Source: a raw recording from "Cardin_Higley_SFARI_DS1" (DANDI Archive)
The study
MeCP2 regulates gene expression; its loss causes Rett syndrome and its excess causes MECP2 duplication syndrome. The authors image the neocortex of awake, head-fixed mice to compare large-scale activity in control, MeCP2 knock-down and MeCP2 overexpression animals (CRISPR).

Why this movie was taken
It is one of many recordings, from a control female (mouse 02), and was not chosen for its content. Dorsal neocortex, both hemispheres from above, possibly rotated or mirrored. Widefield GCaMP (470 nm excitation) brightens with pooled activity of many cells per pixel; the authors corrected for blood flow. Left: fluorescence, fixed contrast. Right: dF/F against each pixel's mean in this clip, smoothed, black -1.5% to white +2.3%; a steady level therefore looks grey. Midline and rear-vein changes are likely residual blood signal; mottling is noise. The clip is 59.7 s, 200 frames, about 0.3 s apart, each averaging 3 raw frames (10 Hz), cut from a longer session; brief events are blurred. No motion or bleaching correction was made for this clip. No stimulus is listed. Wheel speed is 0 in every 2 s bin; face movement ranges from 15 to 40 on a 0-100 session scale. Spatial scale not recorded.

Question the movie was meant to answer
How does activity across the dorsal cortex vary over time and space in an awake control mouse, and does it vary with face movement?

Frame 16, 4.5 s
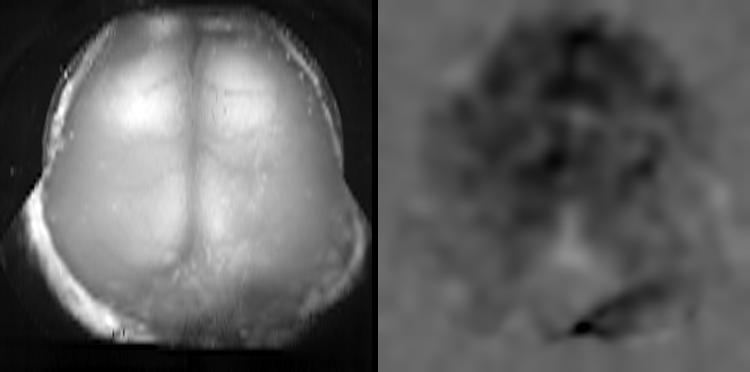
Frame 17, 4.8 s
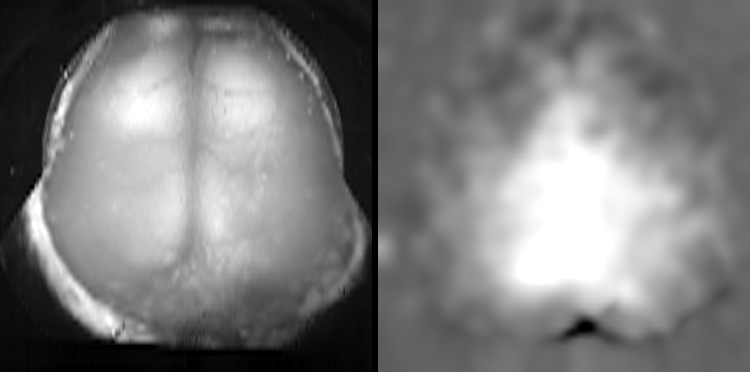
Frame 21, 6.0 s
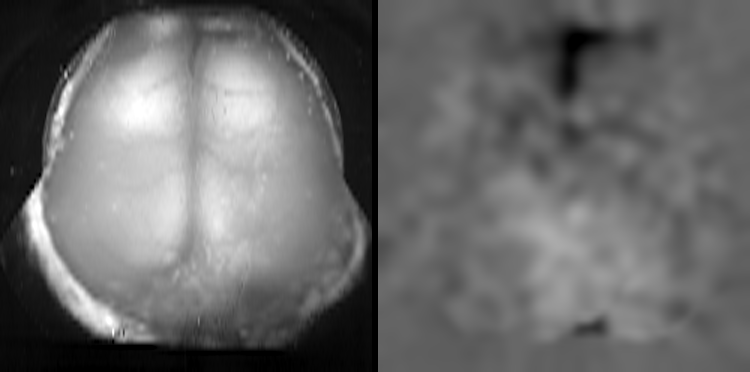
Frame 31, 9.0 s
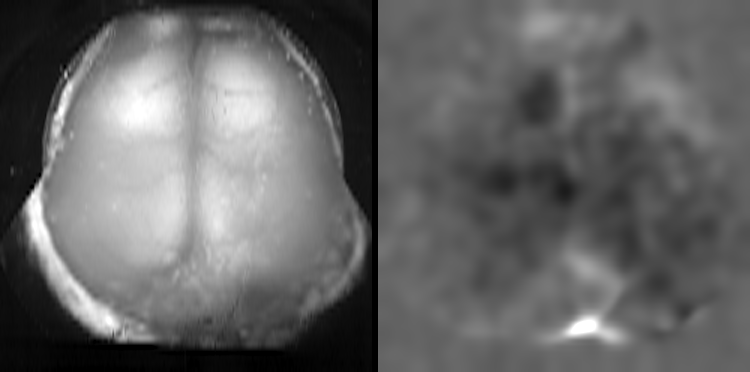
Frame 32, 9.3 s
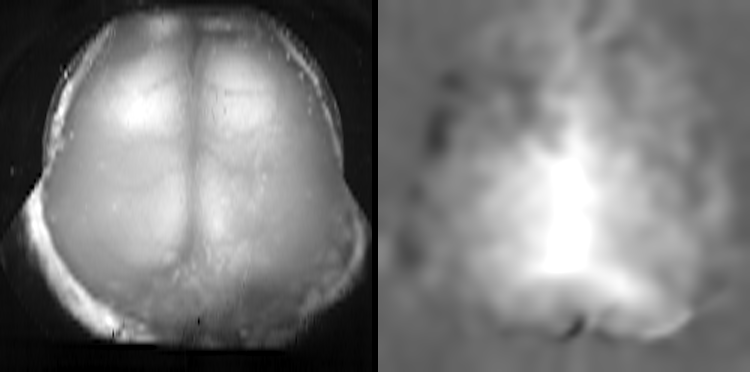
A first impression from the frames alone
The rear edge also darkens around bursts that have no bright flare. The notes counted only bright rear-edge flares before bursts and listed 4.8 and 37.8 s as lacking one. The sheets show the same edge strongly dark at 4.5 and 4.8 s, at 37.5 s (one frame before the 37.8 s burst) and at 58.5 s during the tenth burst. It is bright at 9.0, 20.7 and 32.4 s. A displacement of either sign therefore accompanies most bursts, which fits a neck, muscle or brain movement at their onset better than a single-signed optical signal. Bright edges at 0.0, 3.3, 27.0 and 47.7 s have no large burst in the next frame, so movement alone is not enough. Inference: small body movements may mark the arousal events that recruit posterior cortex, or may inflate the signal.

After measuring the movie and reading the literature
Tissue at window's rear edge jumps around bursts
In one minute from one still-sitting mouse, a small patch at the rear rim of the brain window brightened or darkened sharply one frame before the steepest rise of 9 of 10 large bursts of cortical activity, probably because a small body movement shifted it, although most such rim events led to no large burst.

The cause of these rim events cannot be tested here: there is no body video, muscle or breathing record, or GFP animal. What can be tested is their timing, in one mouse and one minute.

The mouse sat still on the wheel while its posterior cortex lit up in ten clear bursts. The first reader noticed that the rear rim of the preparation darkens as well as brightens around them. The named frames have the stated signs. Ignoring sign, a large rim event falls one frame before the steepest rise of 9 of 10 main bursts, with two expected (p = 7e-5). No other alignment of the 200 does as well; the result survives local jitter of burst times and appears in the unclipped fluorescence panel (p = 0.002).

Several results narrow the claim. Brightening precedes 7 of 10 main bursts; darkening precedes 2, no more than chance, and is enriched only when small bursts are added (5 of 17, p = 0.009). The dark rim at 58.5 s follows its burst's onset. Of 40 large rim events, 31 have no main burst next. And if bursts are dated from the start of their rise, the rim event mostly coincides (6 of 10) instead of leading (3 of 10). Averaging three raw frames blurs the order further. So the two go together within about 0.3 s; who leads is unresolved.

What moves? Raw differences show mixed bright and dark pixels, and the fitted vertical shift of the rim tracks the signal (r = 0.62), though a rigid shift explains only 5% of its variance. Bright and dark events are partly opposite patterns. The bone is still, and the brain shows no added in-plane shift. Loose tissue at the rim, not the camera or head, is the likely mover.

Does movement fake the burst? Probably not. Fifteen rim events of equal size away from main bursts are followed by +0.12% flank change on average (p = 0.07 against null), whereas bursts rise 0.70-1.76%. Focus changes and blood signal remain unchecked.

The likely reading is ordinary: fidgets accompany arousal, and face movement correlates with both rim and cortex (rho 0.61 and 0.80). Breathing is a live rival. That small, easily missed movements go with widespread cortical signals is established (PMC8802326), as is caution about 1% signals (PMC12119086).

No other movie gives a clean repeat. The same mouse's second session is suggestive but has four usable onsets; the other mice lack the patch. I found no paper on this dataset. What remains is practical: rim tissue may serve as a sensitive, unspecific marker of fidgets.

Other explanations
1) Breathing, sniffing or sighing moves the rim (about 15%). For: single-frame events of either sign; little autocorrelation (-0.15 at lag 1), as aliasing would give. Against: locked to burst rises in 9/10. Not separable from fidgets without body video.
2) Motion inflates or creates the bursts (about 8%). Against: 15 rim events away from main bursts, of equal size (mean |e| 1.44 vs 1.51), are followed by +0.12% mean flank change (range -0.62 to +0.83) vs +0.70 to +1.76% in the 10 bursts; no in-plane brain shift; same-frame edge/flank r = 0.09. For: the +0.12% is marginally above null (p = 0.07), this set excluded main bursts by design, focus changes were not measured, and no GFP control exists.
3) Blood or venous signal at the rear edge (about 4%). Against: one-frame duration, either sign, mixed pixels.
4) Chance or threshold choice (about 2%). Against: rank 1/200, local jitter, second readout.
5) Averaging, excerpting or display (about 1%). Clipping is excluded by the left panel; background is flat. Averaging 3 raw frames can blur order and alias breathing, so it can produce an apparent lead, but not the coupling itself. The clip mean only sets the zero. Every-4th-line sampling can exaggerate texture flicker.

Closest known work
Nearest, opened at passages: PMC8802326, a review and guide. It states that fidgets, twitches and postural shifts drive widespread neural and blood signals in head-fixed mice, that ball sensors and video can miss them, that EMG rises before and during movement, and that animals push on the headbar. Same: small movements with cortical signal while the wheel is still. Differs: movement is read from external sensors. Left as new: only the use of rim tissue inside the imaging field as the marker.
PMC12119086 (passages): GFP changes of about 1% at locomotion onset; body movements move the brain relative to the skull, but this is small with different kinetics. Same caveat; differs in using locomotion and having no rim signal.
PMC10120783 (passages): widespread calcium increases at spontaneous locomotion starts. Differs: walking.
PMC7332290 (passages): movement-triggered mesoscale GCaMP signals.
PMC10238096 (abstract only) and PMC11136495 (abstract only): movement or arousal with cortex-wide imaging.

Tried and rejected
PCA of rear texture as motion readout: PC1 unrelated to the edge (r = -0.06), peaks at lag 0. Rigid-shift fits on raw brain intensity: contaminated by calcium signal, replaced by texture-normalised fits. Front and left rims: weaker change at lag -1, poorly related to the edge (r 0.17 and 0.02). Neighbouring rear ROIs at x 250-280 and 130-160: no effect. Rear-band ROIs in other mice: contaminated. Burst size vs edge size: r = 0.21, n = 10. Dark precedence before main bursts: chance level. Movement lead by start-of-rise onsets: 3/10.

